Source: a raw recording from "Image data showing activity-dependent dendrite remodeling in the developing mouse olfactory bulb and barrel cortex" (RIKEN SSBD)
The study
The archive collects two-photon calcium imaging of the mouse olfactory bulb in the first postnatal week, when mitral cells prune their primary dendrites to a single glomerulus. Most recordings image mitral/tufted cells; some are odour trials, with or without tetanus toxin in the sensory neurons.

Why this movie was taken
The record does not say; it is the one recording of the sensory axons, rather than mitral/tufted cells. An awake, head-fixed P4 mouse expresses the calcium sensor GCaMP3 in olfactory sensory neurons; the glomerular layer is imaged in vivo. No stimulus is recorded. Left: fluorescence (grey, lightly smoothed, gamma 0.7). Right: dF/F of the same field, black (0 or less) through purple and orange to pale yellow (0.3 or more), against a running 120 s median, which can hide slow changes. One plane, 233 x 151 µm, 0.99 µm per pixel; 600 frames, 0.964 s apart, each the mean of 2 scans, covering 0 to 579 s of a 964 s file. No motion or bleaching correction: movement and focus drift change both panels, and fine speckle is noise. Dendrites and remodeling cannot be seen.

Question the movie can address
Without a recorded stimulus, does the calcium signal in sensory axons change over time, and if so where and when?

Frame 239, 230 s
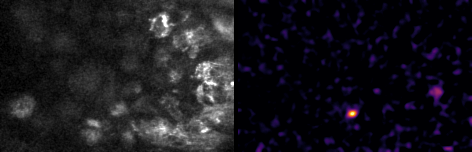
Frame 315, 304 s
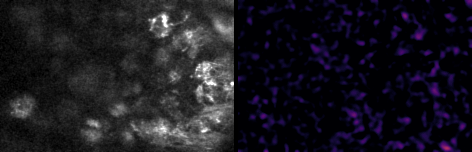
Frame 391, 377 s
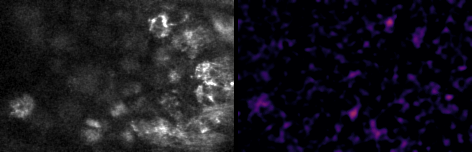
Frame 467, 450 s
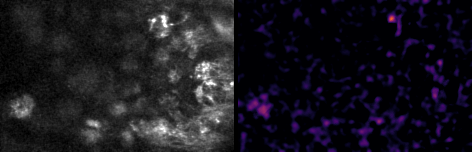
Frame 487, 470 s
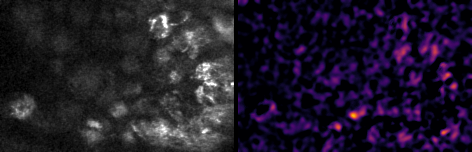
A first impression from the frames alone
One sub-glomerular site switches repeatedly between rest and raised-calcium plateaus while the rest of its patch stays flat. Seen: the site is steady until about 158 s. It then rises at least ten times at the same place (for example 230-237, 309-330, 358-383, 416-431 and near 512 s), often doubling in fluorescence, and returns to rest between rises. Before 463 s the tissue moves too little sideways to explain this. Known: GCaMP3 decays within about a second of a burst, so plateaus of 5-25 s need continued firing or slow calcium handling. Inference: one terminal, growth cone or small fascicle has its own recurrent calcium, independent of the axons expected to share its glomerulus. That differs from the expectation that co-converging axons act together. A motile process entering focus is the main alternative.

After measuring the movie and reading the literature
One tiny axon site brightens repeatedly, alone
In one newborn mouse, a spot about 5 micrometres wide at the edge of a bundle of smell-sensing nerve endings brightened 13 times in about five minutes while the far side of its bundle stayed nearly steady; measured tissue movement does not explain it, but whether the cause is calcium or a small part moving into focus was not tested.

At postnatal day 4, mouse olfactory sensory axons are gathering into glomeruli. A review by the likely source's author says spontaneous activity was found in mitral cells but not in sensory neurons. This one movie of the axons contains a small site that fluctuates strongly.

First, what cannot be tested here: there is no calcium-insensitive label, no second depth and no block of firing. The claim is therefore limited to one site in one animal brightening in place; calcium is inferred.

The site is 4.5 x 5.9 µm, on the margin of a round patch. It is flat for 157 s. It then brightens in 13 events before the tissue moves at about 463 s, each 2-38 s long and 31-63% above rest on average. Counts run from 16 to 6 as the threshold rises, but none falls in the quiet period. Peaks approach a doubling in 5 of 13. The far part of the patch changes by -1 to +5%. The site does not switch between two levels: changes are graded and amplitudes form one peak with a tail.

Tissue movement does not explain the 13. A template of the later real excursion moves by at most about 5% of that excursion in any of them, and the centroid stays within 0.8 px. A local shift that seemed to track the spot disappeared when the patch was masked, so the spot had caused it. The local depth proxy was marginally negative. Of the five events after 480 s, four are contaminated by movement and are set aside.

Display and processing are unlikely sources: the rise is in raw 8-bit pixels, is unchanged by registration and is unsaturated. Averaging two scans per 0.96 s frame, light smoothing and the 579 s excerpt could blur fast bursts into graded rises, enlarge the spot, and hide what follows, but cannot place repeated rises at one point. A single plane could produce them from axial motion.

The best reading is local recurrent calcium (about 60%); a process bobbing axially is the main rival (about 25%). The falls outlast indicator decay of 1-5 per second, so firing must be sustained or calcium slow. Independence from partner axons is unproven.

The nearest phenomenon is slow growth-cone calcium waves in culture, 21-203 s and usually 1-8 per hour. What would be new is a faster, more frequent example in a mouse olfactory axon in vivo. The source paper could not be opened, ten searches found no report, and the other movies label another cell type. The site is the most frequent but not the only local fluctuation in the field.

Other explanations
1. A varicosity or growth-cone process moving axially in and out of the plane (about 25%). For: GCaMP3 marks structure too; graded, seconds-scale changes fit; other sites show lasting step-like changes, e.g. near 111 s; the rest signal at the site shows no distinct structure. Against: same footprint in 13 of 13, no lateral slide, return to the same low level, and rises within a few seconds would need quick, purely axial motion unlike its neighbours. Not excluded.
2. Whole-tissue movement or focus drift: under 5% for the 13 events; it contaminates 4 of the 5 after 480 s. My first local-window y-shift correlated with the spot (r -0.26); it vanished when the patch was masked, so it was caused by the spot itself.
3. Local optical change, e.g. a capillary or blood-cell shadow: about 5%. Local and in place, but large for this; no vessel identified; untested.
4. Photostress-driven calcium (about 5%, overlaps the best reading as a cause). For: starts 158 s into scanning. Against: returns to baseline. Untested.

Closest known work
Nearest by phenomenon: PMC4061854 (opened passages): slow growth-cone calcium waves in cultured hippocampal neurons, time to peak 3-40 s, duration 21-203 s, amplitude 202-707%, usually 1-8 per hour; it cites Xenopus spinal growth cones in vivo. Same: local, slow, recurring. Differs: cell type, culture; here events are shorter, smaller and far more frequent (13 in about 5 min).
Nearest by system: PMC8270923 (opened passages): Xenopus tadpole sensory terminals scarcely show distinct spontaneous events and presynaptic activity is homogeneous; it raises local terminal calcium fluxes as a possibility. Differs: species, and such recurring local rises not seen.
PMC11873734 (opened): review of the likely source; no spontaneous activity in mouse sensory neurons. Differs: population statement.
PMC3907062 (opened passages): fast oscillatory filopodial calcium entries, Xenopus growth cones in culture.
PMC4764868 (opened passages): structural turnover of sensory terminals over tens of minutes, juvenile and adult mice.
PMC13733831 (abstract only): ant sensory neurons, whole-cell events.
Left as new, if calcium: one such site in a mouse olfactory sensory axon in vivo at P4.

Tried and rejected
Two-state switching: rejected. Far co-active pixels: maximum r 0.27, within circular-shift null up to 0.31. Patch co-activity (annulus r 0.56): falls with distance from 0.91 to 0.18, as optical spill would, though weak true co-activity is not excluded. Local y-shift correlation (r -0.26): self-caused, gone with masking. PC2 of the patch: slow monotonic drift in patch shape, not event-timed. Uniqueness in the field: not claimed, since 6 other clusters cross the threshold at least 4 times. P3 comparison: movement-dominated.

